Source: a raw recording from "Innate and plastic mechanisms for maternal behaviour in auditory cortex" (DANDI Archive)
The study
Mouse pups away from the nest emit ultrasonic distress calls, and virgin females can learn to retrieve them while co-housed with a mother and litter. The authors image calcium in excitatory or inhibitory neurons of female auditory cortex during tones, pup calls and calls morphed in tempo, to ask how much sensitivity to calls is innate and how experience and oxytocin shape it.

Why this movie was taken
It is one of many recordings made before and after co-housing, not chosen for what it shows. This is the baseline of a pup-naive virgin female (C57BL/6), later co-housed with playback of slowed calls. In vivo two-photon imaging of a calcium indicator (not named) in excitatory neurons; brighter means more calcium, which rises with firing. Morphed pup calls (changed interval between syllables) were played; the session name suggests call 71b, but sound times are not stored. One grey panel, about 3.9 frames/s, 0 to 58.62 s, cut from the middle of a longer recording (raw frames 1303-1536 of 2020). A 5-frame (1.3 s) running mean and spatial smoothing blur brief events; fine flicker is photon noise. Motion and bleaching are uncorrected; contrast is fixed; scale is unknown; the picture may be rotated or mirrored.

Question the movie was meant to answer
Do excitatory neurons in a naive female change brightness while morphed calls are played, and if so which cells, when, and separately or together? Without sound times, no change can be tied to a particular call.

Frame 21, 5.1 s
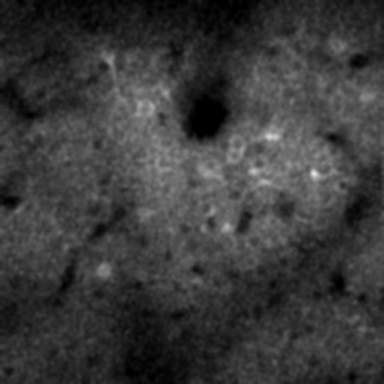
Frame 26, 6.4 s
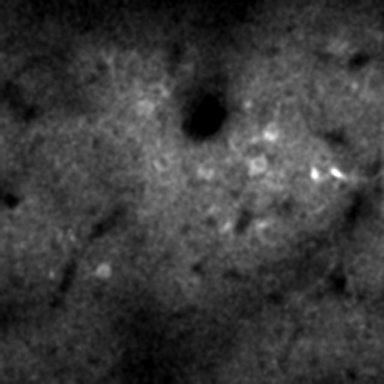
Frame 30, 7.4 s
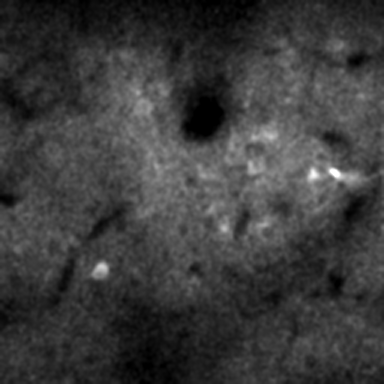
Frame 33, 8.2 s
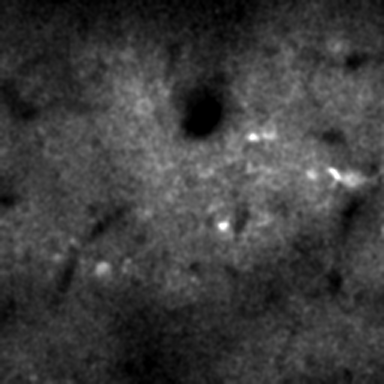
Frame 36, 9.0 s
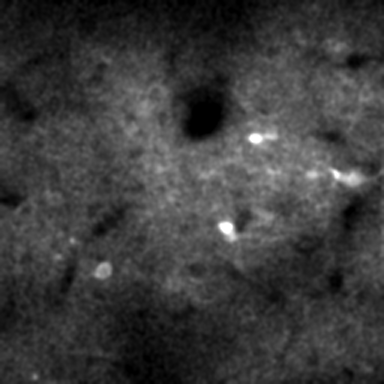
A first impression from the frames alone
A distant forked process lights up just after the periodic neuron on most cycles. Seen: the process brightens near 5.1, 16, 36.3, 45.8 and 56.1 s, typically about half a second after the periodic neuron peaks. It is not evident near 24.7 s and is very strong at 36.3 s. The fork and thin shaft change while nearby ring-shaped somata look similar. Inference: a probable dendrite of another cell shares the timing with variable gain. A common input, perhaps sound, is more economical than direct coupling, and the delay could reflect slower calcium build-up in one compartment. A dendrite that responds on some cycles only would be interesting if its soma is silent.

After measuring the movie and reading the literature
Two cortical structures brighten together on repeating cycles
In one movie of a mouse listening to repeated pup calls, a forked nerve-cell branch and a distant neuron-like structure brighten together about every ten seconds, a rhythm that fits the likely spacing of the sounds, though the sound times needed to prove it are not stored.

What could not be tested comes first: there are no sound times, no unaveraged frames, no full recording and no z-stack, and a pooled test of five other movies for brightening at the same trial phase was not significant (p 0.12). The claim is therefore about one fork and one partner in one movie.

In that movie a thin forked process brightens clearly on five of six cycles, near 5.9, 15.1, 36.4, 45.6 and 56.1 s, with a borderline rise near 25.6 s. Its partner across the vessel is not the dazzling square neuron but a dimmer crescent and spot beside it, active on six of six cycles. A map of pixels that brighten on nearly every cycle picks out chiefly these two places. Their co-timing exceeds all 181 circular shifts and anything the running mean makes from independent noise. Image motion does not share the rhythm, although small sideways steps accompany some cycles, and six control cell bodies do not respond consistently.

Both structures repeat at 40 frames, 10.24 s (p 0.0003 each against jittered cycles), although 39 and 79 frames do about as well. The archive's recordings last 820, 1220 and 2020 frames, each 20 plus a multiple of 40, which suggests one trial per 40 frames (inferred). The economical reading is that two separate excitatory elements answer the same sound. That cause is inferred. A shared body-state or network rhythm remains possible.

The fork tends to rise later: six of six cycles in the smoothed traces, on average 0.46 s (SE 0.34) for the fork and 0.68 s (SE 0.20) for its head. Undoing the running mean leaves the fork later on only four of six. The delay's size and cause are open. The strengths of the two do not track each other (r -0.14, six cycles), which gives no support to direct coupling.

In a matched recording of the same field the fork never lights up: 0 of 230 frames match its shape, against 37 here. A different call, or a slightly different plane, could explain that.

The nearest paper I opened reports tone-evoked calcium in auditory cortex dendrites (PMC9233502); variable calcium along apical dendrites is also known (PMC6974354). The source paper could not be opened. What remains is an ordinary, probably sound-linked response in one probable dendrite, useful mainly because its rhythm hints at the missing trial times.

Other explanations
1. A shared network or body-state rhythm not driven by sound, or a motor/arousal reaction: about 10%. For: no sound times; joint population test not significant. Against: its period equals the inferred trial length.
2. Chance overlap of spontaneous activity: about 5%. For: only 6 cycles. Against: p 0.0003 for each structure, 0 of 181 circular shifts.
3. Motion or focus at the trial period: about 4%. For: x shift steps are negative on 5 of 6 cycles, up to -0.72 px (null SD 0.36); one control soma reached +4.5 on one cycle (null SD 2.3). Against: motion does not fold at 40 frames (p 0.44-0.59), fork vs shift r is 0.05 and -0.16, and 6 control somata show no consistent rise.
4. Direct or polysynaptic drive from partner to fork: about 3%. Against: gains do not track (r -0.14) and a lag of hundreds of ms would be slow for a synapse. Not tested directly.
5. One neuron seen twice: about 3%. Against: no connection seen, gains differ, far apart.
6. Dendrite active with a silent soma: about 3%, untestable as no soma is identified.

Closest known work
Nearest that I opened: PMC9233502 (passages), two-photon imaging of sound-evoked calcium in tuft and basal dendrites of layer 2/3 pyramidal cells in mouse auditory cortex. Same: sound-evoked dendritic calcium in this cortex. Differs: urethane anaesthesia, pure tones, fear learning, sparse labelling, known compartments, stored stimulus times. Left as new: one probable dendrite in a naive female during pup-call morphs, which is an instance, not a principle.
PMC6974354 (passages): visual cortex layer 5 trunk and tuft transients closely follow the soma, with about 40% of somatic events attenuating towards the tuft. Same: variable apical calcium. Differs: area, stimulus, soma identified.
PMC11538960 (not opened; listed): auditory cortex layer 2/3 responses to ultrasonic vocalisations in young mice.
PMC7677212 (source; could not be opened).

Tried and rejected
Measurements against the reading: joint population test in 5 other movies p 0.12 for window 2-8, with rec_15981156 and rec_15980504 negative; my earlier single-movie values used a window chosen after seeing the data. Fork absent in the one matched movie. Counting responsive pixels, phase 0 had the most of the offsets tested, but only 0.75% against 0.42% for the next. Lags unstable after undoing the running mean. Crescent vs square soma r = 0.36 at lag -16, p 0.022, so leakage between these neighbours is not fully excluded for the crescent, and is likely for the spot, whose ROI borders the square soma.
Rejected: the square soma as periodic partner (fold p 0.46); motion as cause; a complete miss at 24.7 s; the ring soma at 144,110 as the fork's cell body, since it does not respond.
Could averaging or excerpting make it? The 5-frame mean cannot create the co-timing (at most r 0.43 from noise), but it blurs the lag; the 60 s excerpt limits the count to 6 cycles. Single-plane imaging hides the soma.

